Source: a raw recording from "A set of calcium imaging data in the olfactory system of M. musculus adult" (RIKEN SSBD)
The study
In vivo two-photon GCaMP imaging in adult mice at several stages of the olfactory system (sensory neuron cell bodies, their axon terminals in glomeruli, mitral/tufted cells), comparing activity during nasal airflow and during odors at several dilutions.

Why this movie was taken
It is one recording of many, here with an increase in nasal airflow (rates unknown) as the stimulus; a companion recording uses benzaldehyde 1:2000. It shows olfactory bulb glomeruli; that the signal is from mitral/tufted cell dendrites is inferred. GCaMP variant and mouse line are not given. Artificial sniffing runs at one cycle per 0.6 s (inferred). Stimulus times are not recorded; onset at about 43 s is inferred from sampled trials of the series. Both panels show the same 509 x 24 µm strip. Top: fluorescence (gray, fixed contrast, lightly smoothed). Bottom: dF/F against the mean of 36-41 s, blurred by 4 µm: black no change, red to yellow to white increase, blue to cyan decrease. There are 264 frames, 0.106 s apart, each the mean of 3 scans, covering 36.0-63.9 s of a 70 s recording. Motion and bleaching are not corrected, so tissue shifts or drift can mimic signal changes.

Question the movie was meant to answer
Does glomerular calcium change when nasal airflow is increased, and if so where along the strip, in which direction and with what timing?

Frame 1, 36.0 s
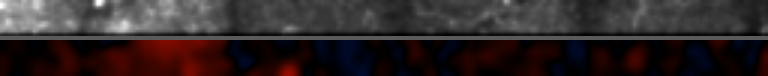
The strip crosses the glomerular layer of the olfactory bulb, where sensory axons expressing the same odorant receptor converge and excite the apical dendrite tufts of mitral and tufted cells, while periglomerular and short-axon cells restrain both sides of the synapse. GCaMP, probably in those mitral/tufted tufts, brightens when depolarization or glutamate receptors let calcium in, and so reports activity pooled over many fine processes. In other work, olfactory sensory neurons also respond to the mechanical force of air, so stronger airflow could drive glomeruli without added odor; it could equally recruit inhibition and lower calcium in some of them.

The bulb is now at rest under artificial sniffing, before the inferred airflow step. One end of the strip holds brightly fluorescent neuropil that stops abruptly at a darker gap, probably a border between glomeruli; beyond it the neuropil is dimmer, with thin brighter processes that look like dendrites. Brightness here reflects expression and focus as well as calcium. Part of the bright territory sits modestly above its own baseline mean, and the rise ends near that border, which would fit a spontaneous or sniff-locked fluctuation in one glomerulus, although bleaching or slight movement could also raise a first frame. Elsewhere small increases and decreases are mixed, with no coordinated response.

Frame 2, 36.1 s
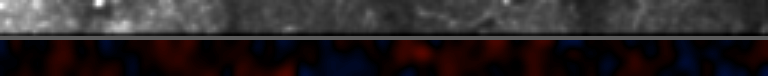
The bulb is still at rest, and the elevation in the brightly fluorescent neuropil has mostly gone within one 0.1 s step, from about 8% to 2% above its baseline mean. Calcium in dendritic tufts is cleared by buffering, pumps and exchangers, and GCaMP then has to release its bound calcium; for commonly used variants in other work, that decay usually takes a few tenths of a second or more. The loss is therefore quick for tuft calcium, but would fit the falling phase of a small transient following each artificial sniff.

The tissue shifts by only about 0.3 µm between these frames, too little to dim a whole compartment this much, and the thin dendrite-like processes beyond the border keep their sharpness. A brief change of focus is harder to exclude, but the equally bright outer neuropil changes by only about 1%. Slow bleaching, suggested earlier, cannot explain a drop this abrupt. No glomerulus shows a sustained change, so this sets the fluctuation that any airflow response must exceed.

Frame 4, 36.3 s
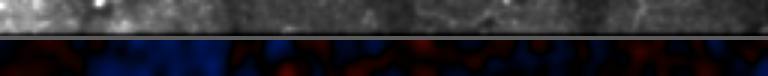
One glomerulus has probably entered the low phase of a sniff-locked calcium rhythm. The brightly fluorescent neuropil now behaves as two units: between the dark gap near the brightest spot and the border already noted, dF/F falls to about 6% below baseline by 36.2 s and stays there at 36.3 s, while neuropil on the outer side of that gap stays near or slightly above its mean. The tufts in one glomerulus share sensory input and are electrically coupled, so they would be expected to dim together.

The decrease fills one compartment while the fine structure stays in place, which favors rhythmic activity over tissue movement, although a small focus shift is not excluded. Since baseline averages many sniffs, this is probably a trough between inputs rather than active inhibition. If so, calcium should rise again within the 0.6 s cycle. Beyond the border, the neuropil shows only scattered flicker.

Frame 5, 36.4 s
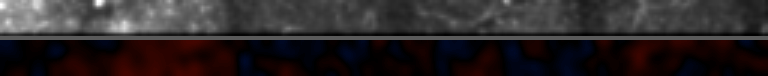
The tufts in the glomerulus that had dimmed have probably received their next sniff-driven input. Its neuropil goes from below its baseline mean to modestly above it in a single 0.1 s step, and the rise stops at the border with the dimmer neuropil, roughly where the earlier decrease stopped. Calcium can enter this fast when sensory axons release glutamate together and depolarize the coupled tufts, and the quicker GCaMP variants can follow such an onset in other work.

The rebound comes within 0.6 s of the first elevation, as a sniff-locked rhythm predicted, and a brief trough fits a pause between inputs better than lasting inhibition. One swing does not establish a rhythm, and a focus shift with breathing or pulse could still contribute. The outer bright neuropil does not rise with it and stays mixed near baseline, which favors local activity over a shared brightness change. Farther along the strip there is only weak, patchy flicker.

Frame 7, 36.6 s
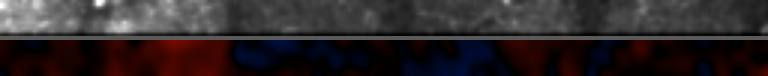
The tufts of the active glomerulus probably reach the top of a sniff-driven calcium transient and begin to recover. dF/F climbs further and fills the compartment at 36.5 s, then eases slightly and unevenly by 36.6 s while staying well above its low point at 36.3 s. Calcium entry during a burst of sensory glutamate release, followed by slower clearance and unbinding from GCaMP, would give this quick rise and softer start to the decline.

The peak comes about half a second after the elevation at 36.0 s, close to the inferred 0.6 s sniff cycle, so the rhythm is better supported, though breathing-linked focus shifts could follow a similar period. The rise still ends sharply at the border, and the outer bright neuropil gains only slightly. Just past the border, neuropil falls weakly below baseline at 36.6 s; lateral inhibition could do this, but one patchy frame is no more than the usual flicker.

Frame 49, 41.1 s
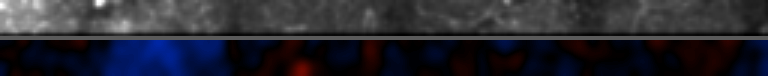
The same glomerulus is still cycling at rest with no net change in activity, so its tufts probably keep receiving a small excitatory input on each artificial sniff. In the last cycle its neuropil is below the mean at 40.5-40.6 s, above it at 40.7-40.8 s, and low again by 41.0-41.1 s. This repeats at about 0.6 s, with a swing similar to that near 36 s and the same sharp border, so the present decrease is a trough rather than new inhibition.

The fall from 40.8 to 41.0 s is about as quick as the rise, so the slow calcium clearance I proposed at 36.6 s is not evident, and sniff-locked focus movement may add to the signal. A dimmer neuropil compartment farther along dips at 40.5-40.6 s and lifts weakly at 40.8-40.9 s, perhaps a second, weakly driven glomerulus, but this is close to flicker. An airflow response must therefore change the size or mean level of this rhythm.

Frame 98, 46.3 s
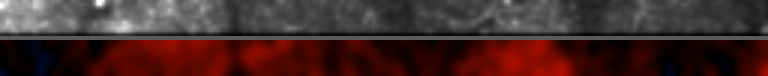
Several glomeruli jump to a higher calcium level at about 43.6 s, probably because stronger airflow is driving their sensory axons harder. The original glomerulus goes from about 7% below baseline at 43.4 s to about 26% above it by 43.7 s, on the upstroke of an expected sniff. Neuropil just past the border reaches about 23%, some 0.1 s later, and the compartment beside the branching dendrite-like processes about 17%, so what looked weakly driven at 41.1 s responds clearly. A bright process at the far edge also jumps; the tissue moves far too little sideways to explain it.

The rhythm rides on the raised level without a larger swing. By 45.9 s the original glomerulus's trough has sunk back to about baseline, while the other two compartments stay about 6% above theirs. In other work, airflow drives sensory axons in about half of glomeruli, to differing degrees (PMC13116878), and calcium may be incompletely cleared between sniffs.

The outer bright neuropil rises only about 7% and is nearly back to baseline within 1.5 s, and the neuropil beyond the next dark gap rises about 5%. The response is therefore graded between compartments, although a focus shift could add to this brief shared part. No compartment shows sustained suppression.

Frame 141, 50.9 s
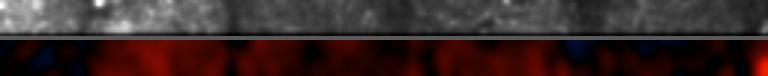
The raised calcium in the responding glomeruli is fading, while the sniff rhythm carries on. The original glomerulus still peaks about 0.6 s apart, at 50.3 and 50.9 s, but its trough at 50.6 s again falls slightly below baseline, so it has lost most of its raised mean without losing its swing. The compartment beside the branching dendrite-like processes has faded by a similar proportion and just reaches baseline at that trough, whereas neuropil just past the border stays about 2-9% above baseline all cycle.

Sensory neurons may be adapting, or periglomerular cells may be curbing glutamate release from their axons. The decline is smooth, over a few seconds, and leaves a residual increase, so it looks less like an abrupt end to the airflow step. The outer bright neuropil sits within 1% of baseline, so bleaching adds little.

The strongest mean increase is now at the far edge, also dipping at 50.6 s. A bright process there brightens in place and has stayed raised since about 43.6 s, so activity in another responding structure is more likely than sideways tissue movement, which is too small; a focus change is not excluded.

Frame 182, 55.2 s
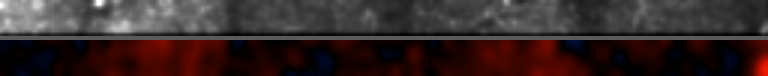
The original glomerulus has returned to its resting mode: its tufts still cycle with each sniff, but calcium now swings both sides of baseline with no clear raised mean. It is above baseline at 54.6 s, below at 54.8-54.9 s and above again by 55.1-55.2 s. The trough, much like those before the airflow step, suggests that sensory drive between sniffs has dropped back, probably through gradual adaptation or presynaptic inhibition. The fall and rise are similarly quick, but the trough stops sharply at the border and the outer bright neuropil hardly changes, which argues against focus movement as the main cause.

The other compartments keep a small residual drive. Neuropil just past the border stays about 1-4% above baseline through the last cycle, and the compartment beside the branching dendrite-like processes, after sagging almost to baseline near 52-54 s, is clearest at 55.1-55.2 s. The far-edge process stays bright, dipping with the sniff at 54.9 s.

A small arched process beyond the border brightens in place from about 51.4 to 53.6 s, without a matching change in its surroundings. It is probably a single neurite or small cell with its own activity, not part of the shared response.

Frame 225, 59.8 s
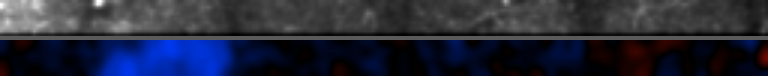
The tufts of the original glomerulus now hold less calcium than before the airflow step, after an abrupt drop at about 56.0 s rather than a gradual decline. From the trough then due, its calcium fails to recover to baseline at the next sniff and reaches about 23% below baseline at 56.7 s. It then stays below baseline through every sniff: low at 59.1 s, partly recovered by 59.3 s, deep again at 59.7 s and easing at 59.8 s. The rhythm therefore continues around a mean about 15% below baseline, with a somewhat smaller swing.

The residual increases just past the border and beside the branching processes end at about the same time, and the far-edge increase fades within about a second, so the stronger airflow has probably stopped. Adapted sensory neurons, or lingering inhibition of their axon terminals by periglomerular cells, could then leave each sniff delivering less glutamate; inhibition during continued flow is also possible.

The compartment beside the branching processes sits only about 3-4% below baseline, and neuropil beyond the next dark gap stays slightly above it. The outer bright neuropil is about 2% below, so uniform bleaching cannot explain the local loss; sideways movement is too small, although a focus shift might add. The arched process brightens again near 56.8-57.5 s, while the tufts beside it stay low.

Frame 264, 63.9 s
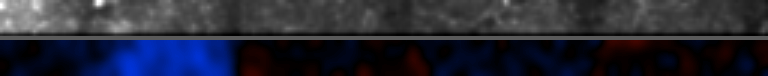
The original glomerulus remains in its undershoot but is slowly recovering, so its tufts probably still receive less net excitation than before the airflow step. Calcium is low at 63.3 s, recovers almost to baseline by 63.5-63.6 s, then sinks again by 63.8-63.9 s. Each sniff therefore still drives the tufts, around a lowered mean. The troughs, now about 16-18% below baseline, are shallower than the 23% near 59.8 s, and the peaks are higher, so the lowered state is lifting by a little under 1% per second. Fading adaptation of sensory neurons or of inhibition at their terminals could produce so slow a recovery; a small relaxing focus shift could too.

Just past the border, neuropil rises about 3% above baseline at 63.5-63.6 s, in step with that partial recovery, so it probably shares the sniff input without the undershoot. The compartment beside the branching processes stays about 2% below baseline, and the one beyond the next dark gap stays slightly raised.

Overall, this movie suggests an abrupt, graded calcium increase across several glomeruli with airflow, which fades within seconds, followed in one glomerulus by an abrupt, longer decrease; without recorded stimulus times, neither can be firmly tied to airflow onset or offset.

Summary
Sensory axons excite mitral/tufted tufts within each glomerulus, and GCaMP reports their pooled calcium. From 36 to 43 s the original glomerulus cycled about every 0.6 s, by roughly 8% either side of a steady mean, probably driven by artificial sniffs. At about 43.6 s calcium jumped within a few frames, to about 26% above baseline there, 23% just past the border and 17% beside the branching processes. The raised level then faded with a time constant of about 2.5 s in the original glomerulus, to a weak plateau near baseline by 55 s, while the rhythm continued. At about 56.0 s calcium there dropped abruptly, to about 23% below baseline at 56.7 s, and then recovered slowly, by a little under 1% per second.

The residual increases elsewhere also ended near 56 s, so the sequence resembles drive, adaptation, then removal of drive from an adapted circuit. The outer bright neuropil rose only about 7%, for little more than a second.

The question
Partly. Glomerular calcium probably changes with airflow. It increases at about 43.6 s, close to the inferred onset, in several compartments: the original glomerulus, neuropil just past the border and the compartment beside the branching processes. A bright process at the far edge also brightens from the same time, which sideways movement is too small to explain. It decreases at about 56.0 s, which may mark the flow's end; only the original glomerulus undershoots strongly (about 15% in mean, against 2-4% or less elsewhere). In the companion benzaldehyde recording of the same strip, the original glomerulus changes little and shows no such drop, while the compartments just past the border and beside the branching processes respond strongly, which supports reading them as separate glomeruli. Tissue shifts stay below about 1 µm and cannot account for these changes, but missing stimulus times, a single trial and uncorrected focus shifts, which airflow itself could cause, prevent a firm attribution.

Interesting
1. The original glomerulus responds to two apparent transitions with opposite signs, and its response fades between them. It may signal changes in flow rather than steady flow. Confident in the pattern, less in the cause. Vary step length and size with recorded flow, image the sensory axons separately, and block GABA-B receptors to test presynaptic inhibition.

2. The sniff rhythm continues with nearly the same swing while mean calcium rises and fades, shrinking only somewhat during the undershoot, so sniff timing and sustained drive may be carried partly independently. In rats given odor, voltage imaging likewise separates a tonic component set by flow rate from a phasic one set by inspired volume (PMC3398873). Confident in the rhythm; sideways movement is too small to produce it and the equally bright outer neuropil hardly shares it, but its quick falls leave a focus contribution possible. Record the sniff cycle, image faster, and co-image a calcium-insensitive fluorophore.

3. Glomeruli with similar initial increases differ in recovery: at 63.9 s the original is still suppressed, while neuropil just past the border is near baseline. Receptor types may differ in mechanosensitivity, or inhibition may be local. Low confidence from one trial. Repeat trials over identified glomeruli, and compare sensory neurons lacking mechanosensory signaling.

